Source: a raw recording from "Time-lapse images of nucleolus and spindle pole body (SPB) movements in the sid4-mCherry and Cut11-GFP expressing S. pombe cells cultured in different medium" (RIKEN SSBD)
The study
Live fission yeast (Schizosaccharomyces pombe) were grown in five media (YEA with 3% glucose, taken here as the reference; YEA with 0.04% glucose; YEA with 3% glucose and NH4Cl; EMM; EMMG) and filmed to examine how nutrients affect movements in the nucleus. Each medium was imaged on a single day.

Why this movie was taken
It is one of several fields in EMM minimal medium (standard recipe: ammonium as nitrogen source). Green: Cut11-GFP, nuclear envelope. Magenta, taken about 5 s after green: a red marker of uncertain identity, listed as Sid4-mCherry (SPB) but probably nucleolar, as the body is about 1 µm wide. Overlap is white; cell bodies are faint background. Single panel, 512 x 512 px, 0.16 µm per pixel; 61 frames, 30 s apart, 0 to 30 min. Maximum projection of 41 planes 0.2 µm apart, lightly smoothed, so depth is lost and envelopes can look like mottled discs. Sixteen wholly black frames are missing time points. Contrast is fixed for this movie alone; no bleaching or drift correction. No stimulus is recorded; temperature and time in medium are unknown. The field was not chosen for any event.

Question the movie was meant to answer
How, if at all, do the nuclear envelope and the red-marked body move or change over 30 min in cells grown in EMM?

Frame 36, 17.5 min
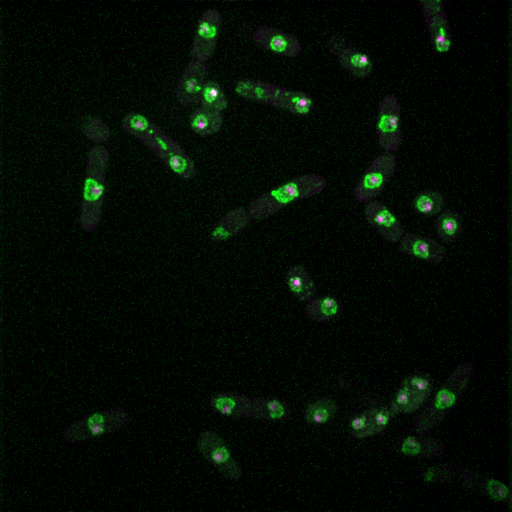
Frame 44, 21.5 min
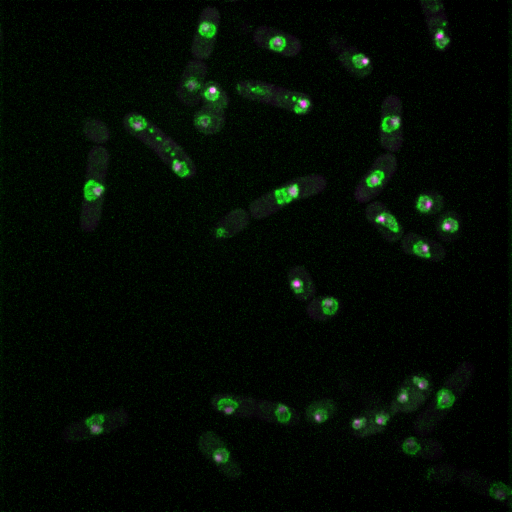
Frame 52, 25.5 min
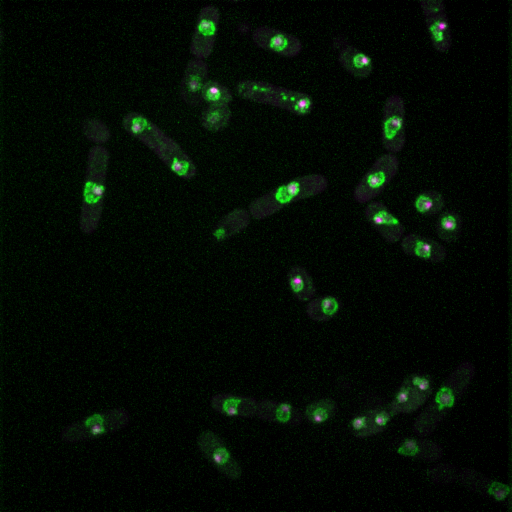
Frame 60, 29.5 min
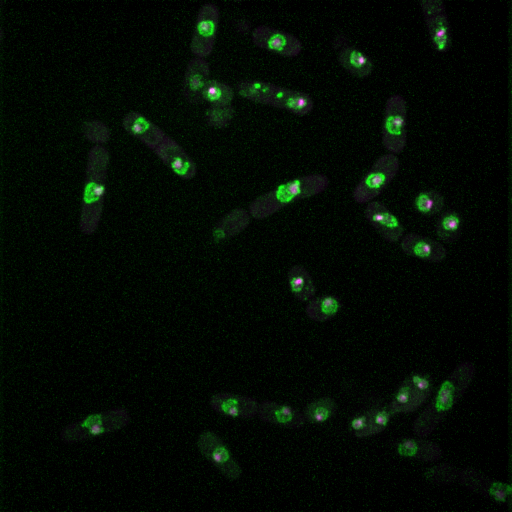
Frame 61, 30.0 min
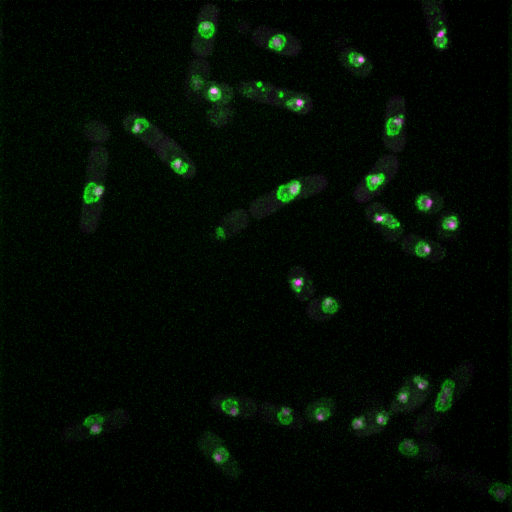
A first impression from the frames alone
Cut11 bridge remnants become fewer, rounder and brighter instead of fading. Seen: the broken bridge leaves many small, dim beads, but by 28-30 min only about three compact spots remain. One or two of these, on the dimmer daughter's side, look as bright as or brighter than the nuclear rim. The spot nearest the brighter nucleus stays separate from it. Simple degradation or dispersal should dim the beads. Inference: the remnants may coalesce into a stable membrane or pore-protein body, or be gathered at a site such as the septum or a degradative compartment. Two beads overlapping in projection, or a bead moving into better focus, could look similar.

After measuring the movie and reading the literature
Bright nuclear-bridge beads linger in one cell
In one of seven dividing fission yeast cells, pieces of the broken nuclear bridge were still bright about 17 minutes later and two of them came together, while the other six lost nearly all of theirs, but the images were flattened in depth, so the cause remains unknown.

The deciding test, following beads through the raw z-stack, could not be run. Each frame is a maximum projection, so overlap or a bead rising into the imaged depth can imitate coalescence, and late spots are saturated. No membrane, autophagy or vacuole marker is present, so mechanism is untested.

During fission yeast anaphase a thin bridge of nuclear envelope joins the daughter nuclei and then breaks. In 1 of 7 cells scored (2 in EMM, 5 in YEA), bright Cut11-GFP beads were still there about 17 min after break-up. Boxes around the two bead groups sum to 9,632 units at 22.5 min and 12,791 at 30 min. The other EMM cell reached zero by 27.5 min, and YEA cells A, B and D cleared about 6 to 13 min after break-up. C and E lost most signal but gave a few late bead readings near a nucleus (0.97 and 1.45 of rim brightness at 30 min) and were followed only about 10 min. Only one of five other movies held scorable breaks, so nothing can be said about medium.

On the right, one pair of beads is seen to meet: apart at frames 51-53, touching at 56, moving together at 57-61. Fitted signal was 7,379 before and 5,678 at frame 57, ending at 4,929, against 3,335 for one bead. Two centres still fit better, so a cluster is likely and fusion is not shown. Against simple brightening, this bead had lost about 40% before the meeting, a middle bead faded away, and the right group lost 31% from frame 53 to 61. One partner came from the nuclear rim rather than the broken thread.

On the left, brightening is real in the projection but a depth change is about as likely as gathering: signal jumps 37% in one frame, and the left tip is dimmer than the cell middle early and late. No field-wide focus step occurred. The left daughter lost its red signal within 3 min; that may be a failing nucleus or one leaving the stack, so I do not rest a cause on it.

'Fewer' is seen by eye, but automated counts fall only from about 7-8 to 5-6, and 'rounder' could not be measured.

The record is silent and its paper was not found. The nearest paper opened, PMC11148042, covers midregion pore disassembly and envelope breakdown; what remains new is persistence and one clustering event in one cell. Slow or variable clearance is an adequate ordinary reading.

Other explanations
1. Depth/stack edge, for the left spot and left nucleus (about 50%). For: the left end is dimmer than the cell middle in f1-8 and f56-61, and falls from 10.8 and 12.9 (f25-39) to 5.4 and 8.3 (f56-61) in the two bins inside the tip, against little change mid-cell; one-frame 37% jump with slight return of red; another nucleus in this field fades to 0.55 and YEA cell F's partner nucleus is never seen. Against: no field-wide focus step; cannot explain the right pair's approach.
2. Right beads superposed in projection (about 30%). For: two centres still fit. Against: together for f57-61, moving together.
3. Ordinary variation or slow clearance in EMM (about 30%). For: only two EMM bridges scored, one each way; a top-right EMM cell cut by the frame keeps beads near its nucleus; signal losses listed above. Against: the EMM control reached zero by 27.5 min, about 12 min after break-up.
4. New Cut11 arriving in beads (about 10%). For: tight-box total rises f50-53. Against: rim-derived bead and left depth change account for it more simply.
5. Noise, display scaling, splicing (under 5%): fixed contrast, registration within 0.3 px, beads seen in successive frames.

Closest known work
Nearest opened: PMC11148042 (passages read). Same: fission yeast anaphase midregion, pores disassemble, local envelope breakdown with discontinuous membrane staining; breakdown is delayed in taz1-delta at 19 C. Differs: Nup60, Bqt4, NLS and ADEL markers; the passages read do not describe long-lived, clustering Cut11 beads. What is left as new is only that persistence and one clustering event in one cell.
PMC10659188 (passages read): yep1-delta accumulates cytoplasmic nucleus-derived membrane puncta. Differs: autophagy mutant, Bqt4/Pus1, not mitotic bridges.
PMC2953530 (passages read): Cut11-GFP-bounded nuclear fragments without a spindle. Differs: whole-nucleus fission.
PMC10298490: opened, no match to search words.
PMC13201548 (nucleophagy) and PMC13180977 (annulate lamellae): abstracts only, not opened.

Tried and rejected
First crop missed the cell, redone. Field-wide drift or focus step at f52-53: not found. Steady loss of all bead signal: not found, although individual beads did fade. Fusion: not established. Bead rounding: not measurable. Failed septation: not pursued, a faint septum-like zone is visible in the target. My earlier use of a check as evidence that the left end does not dim was wrong for later frames and is withdrawn. A first control measurement failed, replaced by a check. A guessed paper id was irrelevant.

